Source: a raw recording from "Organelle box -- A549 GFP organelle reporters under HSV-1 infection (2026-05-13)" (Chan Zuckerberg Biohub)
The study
Live A549 human lung adenocarcinoma cells, each well carrying one GFP-tagged organelle marker, are left uninfected or infected with mCherry-tagged herpes simplex virus 1 (HSV-1) at MOI 3 and imaged on a spinning-disk confocal.

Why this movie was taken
It is one of 16 fields from infected well C4; nine uninfected fields of the same marker come from well D4. The collection pairs organelle reporters with label-free, viral and nuclear images over time. The field was not chosen for what it shows. Four panels show one field: top left, GFP-EEA1 (early endosomes), a maximum projection that may not span the cells' whole depth; top right, phase reconstructed from brightfield, one plane; bottom left, viral mCherry, which fills infected cells, one plane; bottom right, Hoechst (DNA), one plane. There are 8 frames, at 0, 3, 6, 9, 12, 15, 18 and 21 h after virus was added; 0.352 µm per pixel. Cells can move, divide or detach unseen between frames. Fluorescence has fixed contrast and gamma 0.7, and the brightest parts can saturate; bleaching, drift and focus are uncorrected. Fields of one well may overlap and are not independent replicates.

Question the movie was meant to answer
What, if anything, changes in the EEA1 signal, cell shape, viral mCherry and nuclei over 21 h after virus is added, and how does this compare with uninfected fields?

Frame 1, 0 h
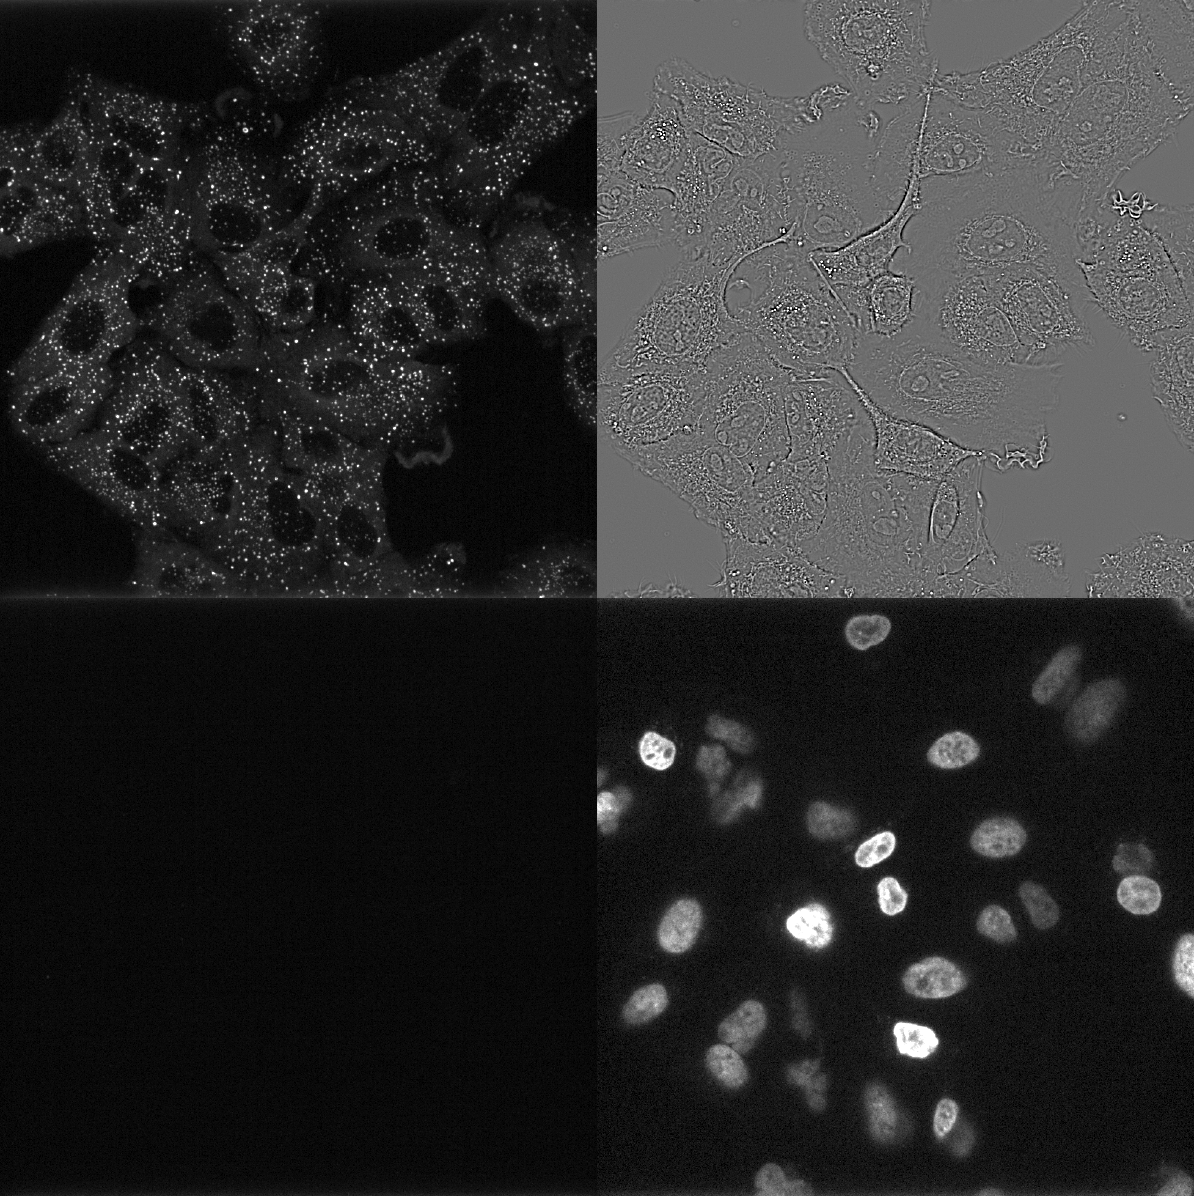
These A549 lung epithelial cells sort what they take up through early endosomes, where EEA1 binds Rab5 and the lipid PI3P and tethers vesicles so they can fuse. From there, cargo is recycled to the surface or passed on toward lysosomes. GFP-EEA1 shows this compartment as separate puncta, roughly 70–90 resolved per cell, spread through the cytoplasm over a faint haze that is probably unbound cytosolic protein, with the nuclei left dark.

HSV-1 enters by fusing at the plasma membrane or after endocytosis, depending on cell type, and its capsid then travels to the nucleus, where viral genes are transcribed. The experiment asks whether infection reorganises the endosomes, cell shape and nuclei. At MOI 3, random delivery would leave only about 5% of cells without an infectious particle.

At 0 h no cell has detectable viral mCherry, as expected before viral gene expression; this says nothing about whether particles have already bound. Most cells are flat and spread in contacting patches, with nucleoli visible in phase, while a few narrower cells extend long processes across or between neighbours. Nuclei already differ: many are smooth ovals, some are lobed, and several are small and intensely Hoechst-bright. Compact or lobed nuclei seen later therefore cannot automatically be blamed on the virus.

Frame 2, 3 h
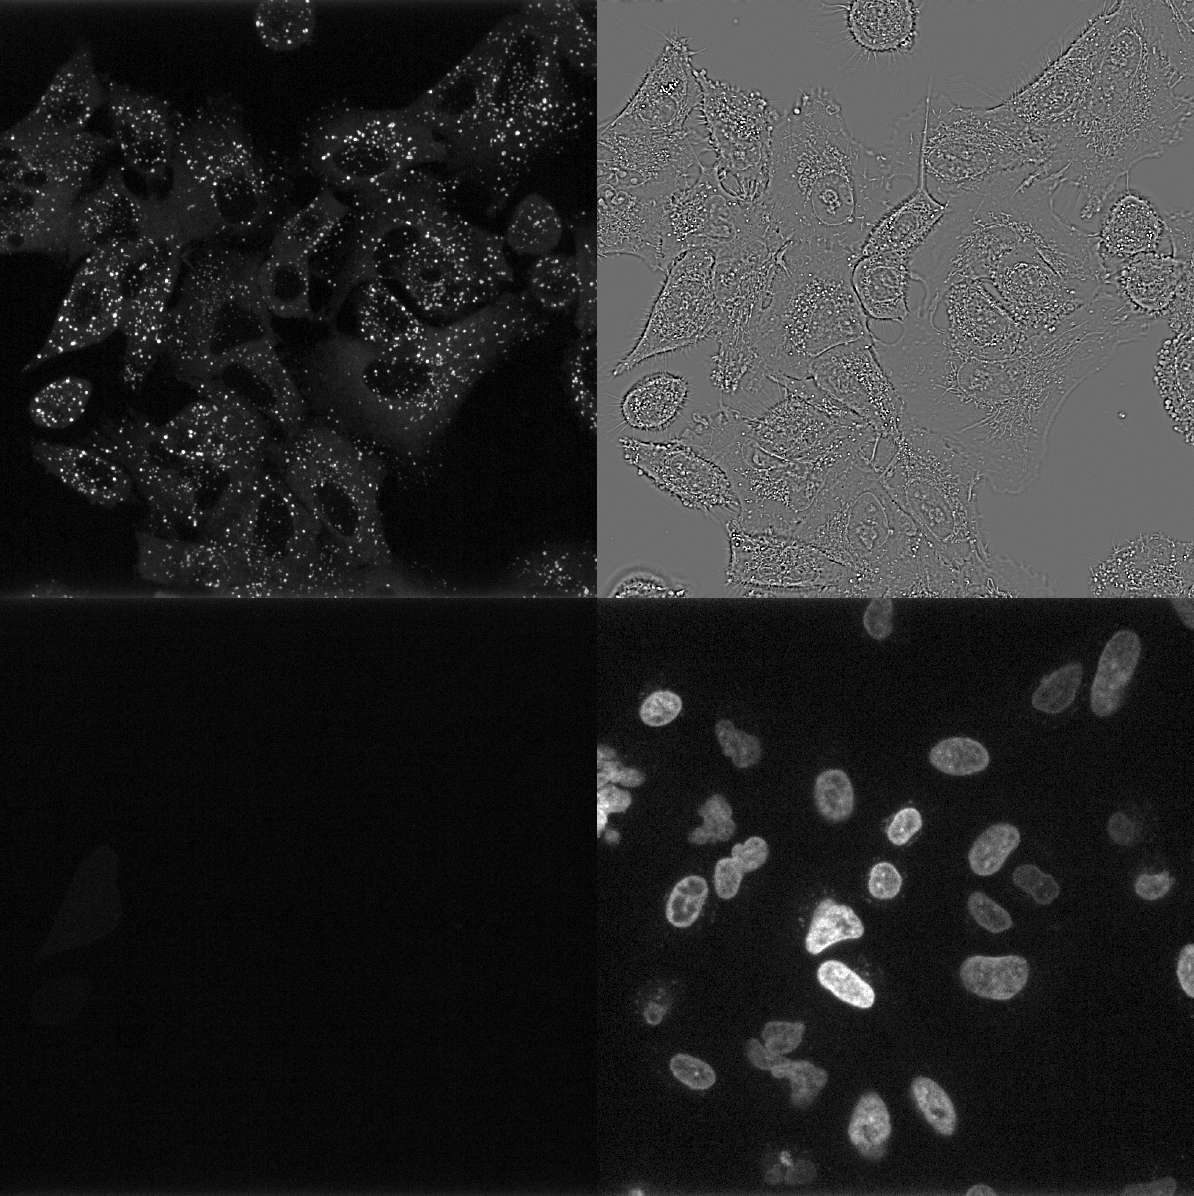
Viral gene expression is just becoming detectable. Two neighbouring cells at the left edge of the patch show very faint mCherry, the timing expected if incoming genomes have reached the nucleus; the remaining cells may be infected but still below detection. One of the two has drawn into a tapered shape, the other has rounded, and both carry coarse, bright EEA1 puncta. The tapered cell's nucleus has large Hoechst-poor areas, which could be nucleoli or early viral replication compartments.

Several other cells without visible mCherry have also rounded, some keeping fine retraction fibres, and gaps have opened in the left patch. Rounding therefore does not yet track the reporter. Uninfected cells stay spread over the same interval, which favours early infection, but ordinary shape change or different handling of the wells is not excluded.

Across the field EEA1 puncta thin out from about 7.3 to 6.0 per 100 µm² of cell and become slightly larger and brighter, consistent with endosome fusion or clustering. In uninfected fields density falls only 5–7% and puncta get dimmer, so the coarsening is probably a response to the virus, although rounding also alters the projection.

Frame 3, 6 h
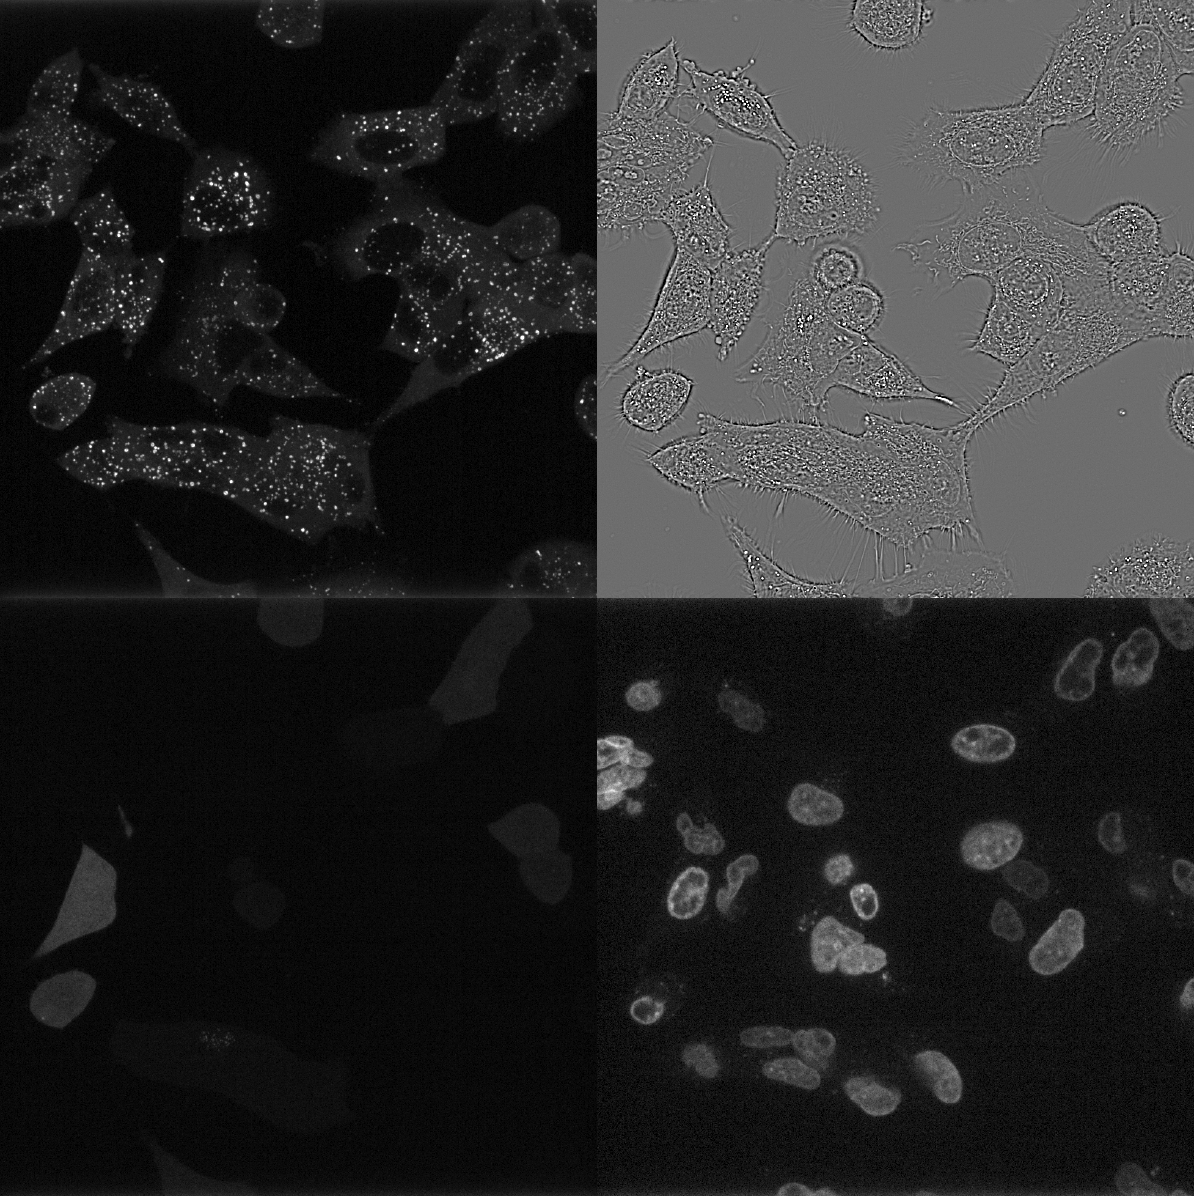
Viral gene expression is strengthening and spreading unevenly. The two first reporter-positive cells are now clearly filled with mCherry, and fainter signal appears in others, including cells at the upper right and rounded pairs at the centre and right. Several positive cells have pushed Hoechst-stained DNA into a rim around a poor interior, as expected when viral replication compartments displace host chromatin. This favours the replication-compartment reading for the tapered cell, though DNA stain alone cannot identify them.

The cells have retracted into islands fringed by retraction fibres, now covering 46% of the field instead of 65%, suggesting weakened adhesion or greater contractility. The narrow central pair lost its long process and rounded, while the brightest cell remains tapered. The lower group forms one body with several nuclei and faint, continuous mCherry: possibly virus-driven fusion, but tight packing is not excluded. A cluster of small mCherry foci lies within one of its nuclei, so tagged or reporter protein is already gathering there while the surrounding cytoplasm is barely labelled.

EEA1 does not follow mCherry: a reporter-negative cell has coarse perinuclear endosomes, the tapered cell's puncta are slightly fewer and finer than at 3 h, and the central rounded pair shows mostly haze.

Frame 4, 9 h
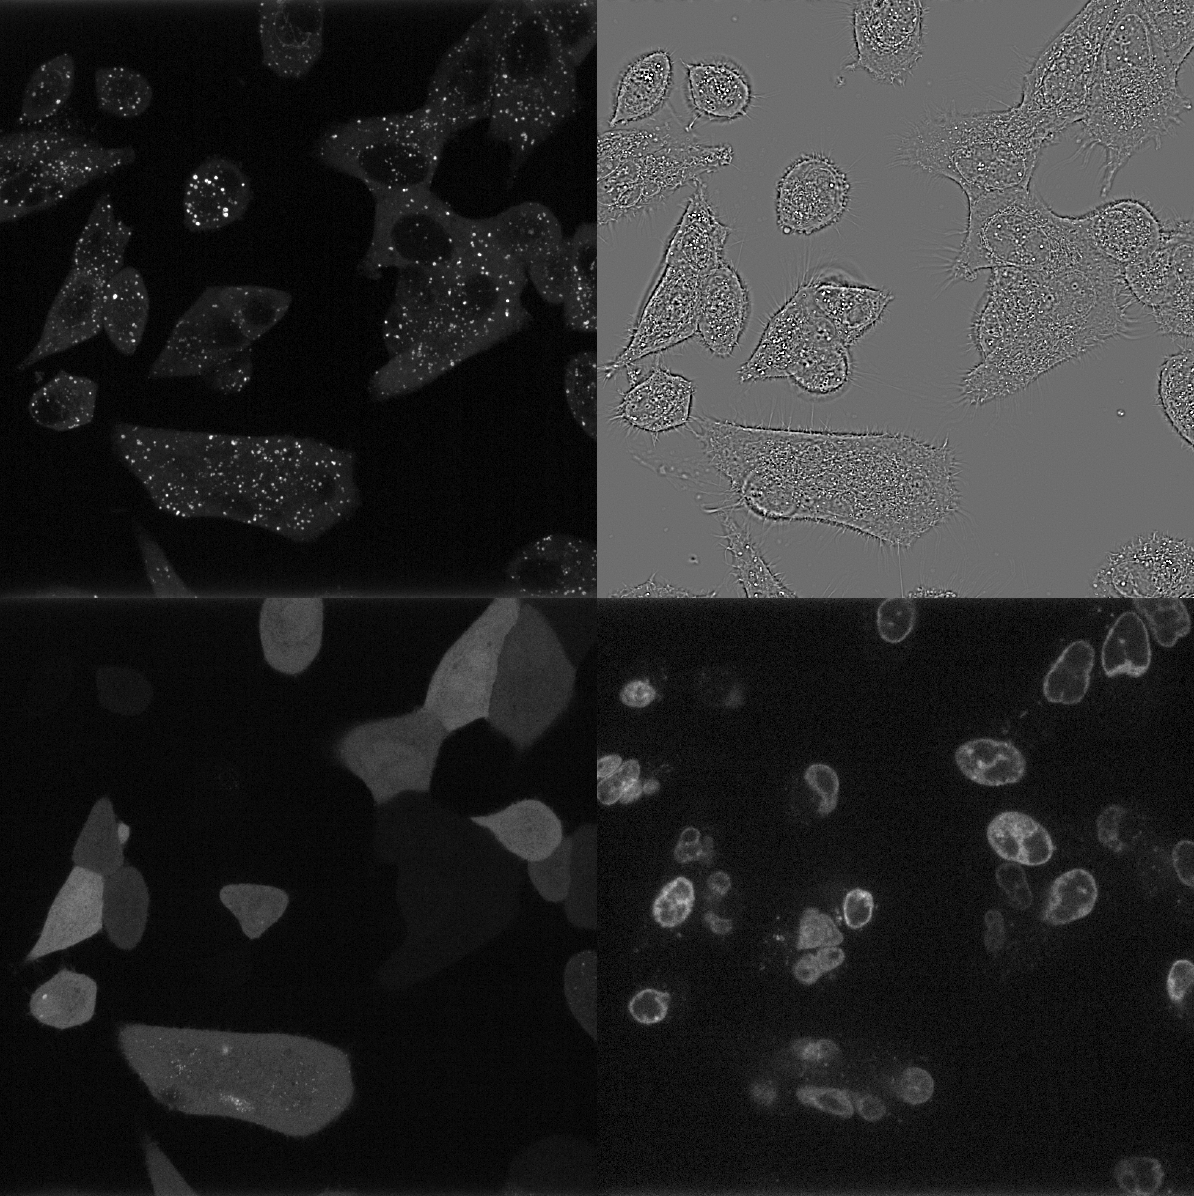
Viral gene expression has spread through most of the field. Neighbours keep sharply different mCherry levels, so timing or viral dose probably varies from cell to cell; even at MOI 5, mCherry onset in other cells differed by more than 3 h (PMC5671993). Against that contrast, the even mCherry across the lower multinucleate body strengthens the case for shared cytoplasm. The large right-hand patch, faint over several nuclei, may be another fused mass. In the lower body the brightest mCherry foci lie within two nuclei, which favours nuclear assemblies of labelled protein over lysosomal material.

Hoechst-stained DNA is now pushed into rims or strands in the upper-right and right-hand nuclei, consistent with growing replication compartments.

The lower body and left cells have retracted further, yet one central rounded cell respread into a triangle as its mCherry rose, so rounding is not one-way.

EEA1 puncta in the upper-right cells are about 30% dimmer but no fewer than at 6 h, and haze persists, so EEA1 may be leaving membranes. Uninfected fields dim far less, so bleaching does not explain it. The lower body keeps many puncta. The cell with the coarsest endosomes has rounded, and its nucleus has become smaller, indented and rim-stained, with a few very faint mCherry specks inside it. That nuclear form suggests infection despite the missing fill; stress remains possible.

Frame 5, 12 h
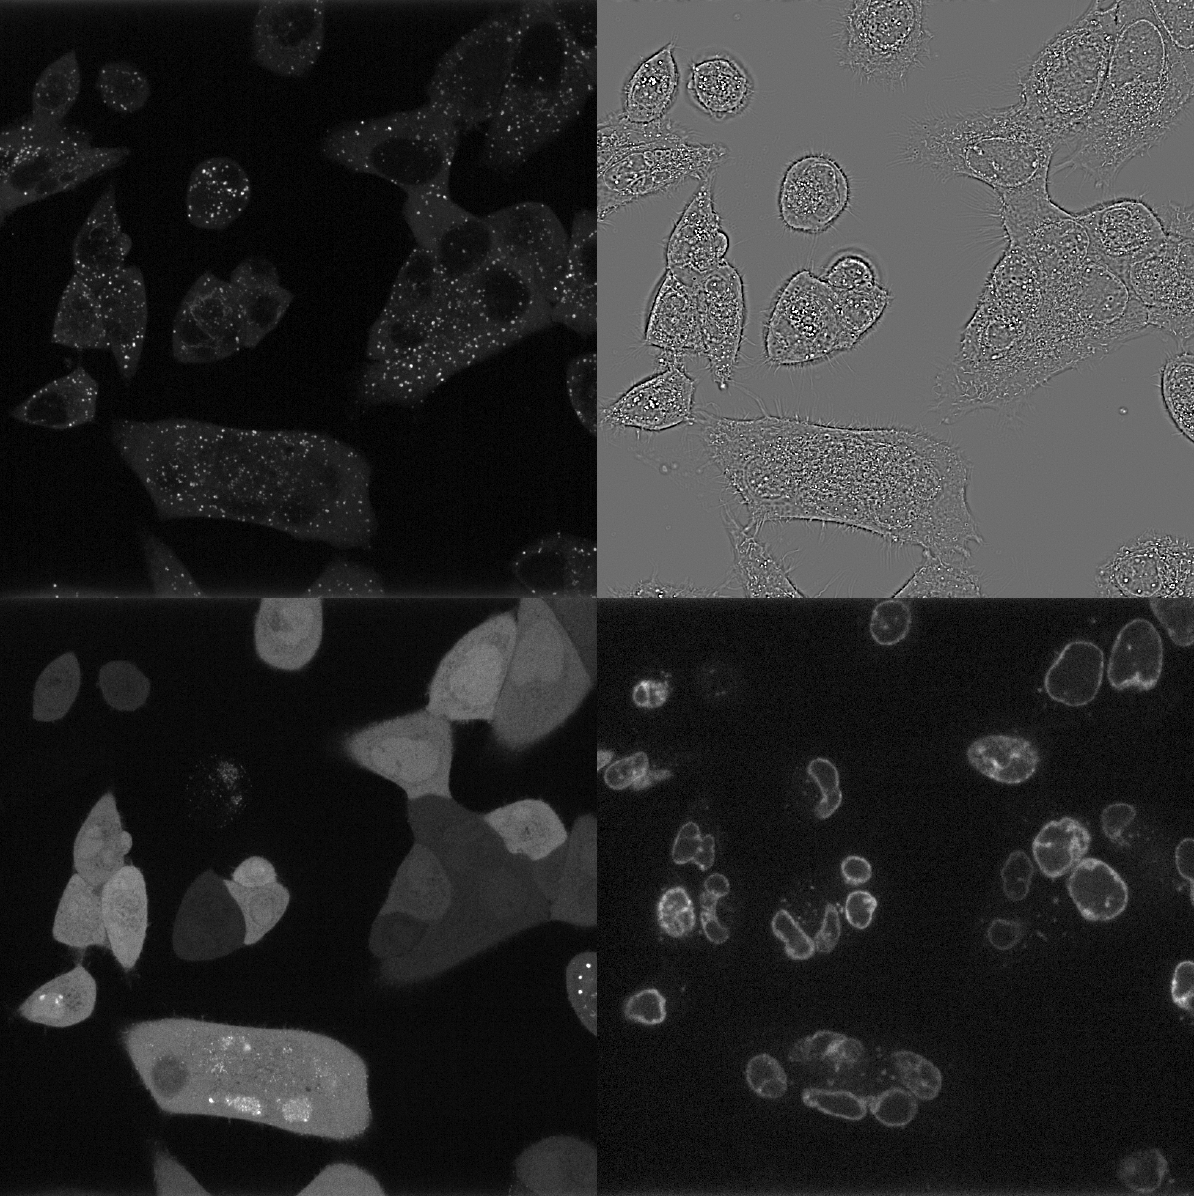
Infection is moving into a nuclear phase. Viral mCherry has risen in nearly every cell and appeared in new ones, including the spindle at the upper left and the large central cell; the left-edge patch remains dark. In the upper-right cells the nuclei now exceed the cytoplasm in mCherry, and Hoechst-stained DNA forms thinner rims around swollen interiors, as expected of enlarging replication compartments.

In the lower multinucleate body, mCherry foci now fill parts of several nuclei, and foci overlie nuclei in two other cells, further supporting nuclear assemblies of labelled protein. One nucleus at the end of the body stays mCherry-poor. Either nuclei sharing cytoplasm differ in stage, or it belongs to a separate cell pressed against the body.

The right-hand patch is not wholly fused, since at least two cells within it have distinct mCherry levels.

EEA1 puncta are dimmer and finer in the lower body, but plentiful in the right patch. In the coarse-endosome cell, mCherry foci brighten without diffuse fill. Almost all the brightest signal lies within a nucleus that covers about a third of the cell, so nuclear accumulation fits better than ingested viral material. Its EEA1 puncta have become finer and do not mark these foci. The tapered left cell has withdrawn its tail.

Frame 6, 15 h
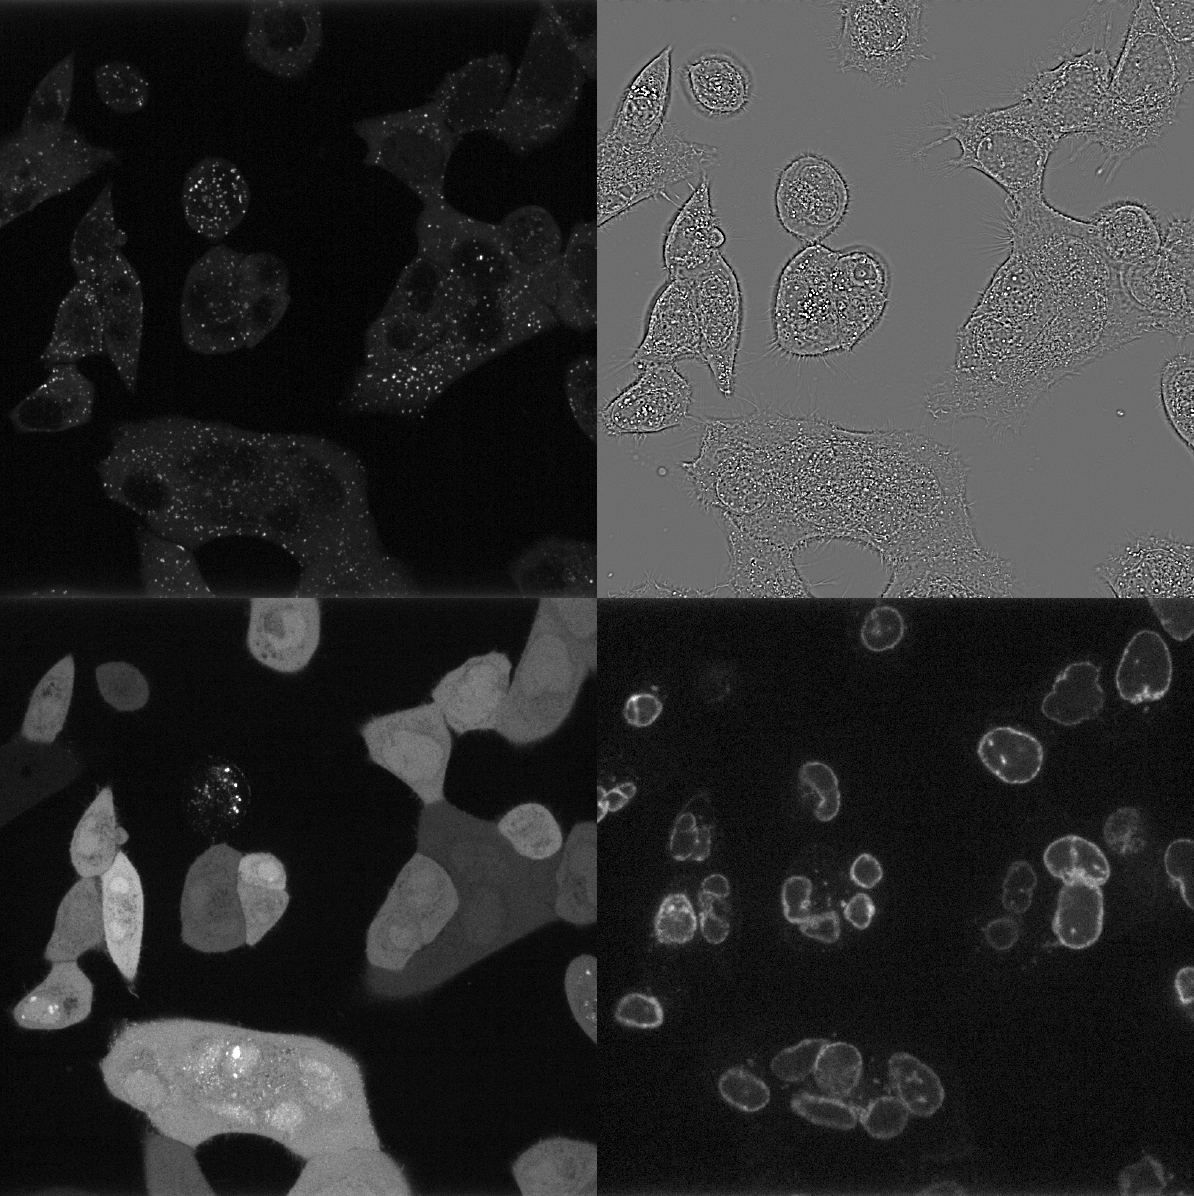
Infection is catching up in lagging cells and nuclei. At the end of the lower multinucleate body, the formerly mCherry-poor nucleus is now as bright as, or slightly brighter than, the cytoplasm around it. A darker crescent of cytoplasm beside it suggests it may lie in a separate, later-infected cell. Hoechst-stained DNA in the upper-centre nucleus and the two large right-patch nuclei has changed from clumps to thin rims, consistent with expanding replication compartments. The left-edge patch now shows faint mCherry, and one of the left spindle cells has become the brightest of its group.

Two nuclei in the right patch now lie in cytoplasm of equal mCherry where levels differed at 12 h. Fusion is possible, but the later cell may simply have caught up, and indentations remain where the two meet. The surrounding dim cytoplasm stays sharply separate, so contact alone does not mix contents. The lower body has also met the lower-right cell, with a faint mCherry step still between them.

EEA1 puncta fade in the left-edge and upper-right cells but remain numerous in the right patch and lower body, so endosome loss is uneven. In the coarse-endosome cell, mCherry foci become larger and brighter, mostly inside the rimmed nucleus, still without diffuse fill. This supports a restricted or unusual infection over simple uptake. Its EEA1 puncta are now smaller and more numerous than at 9 h.

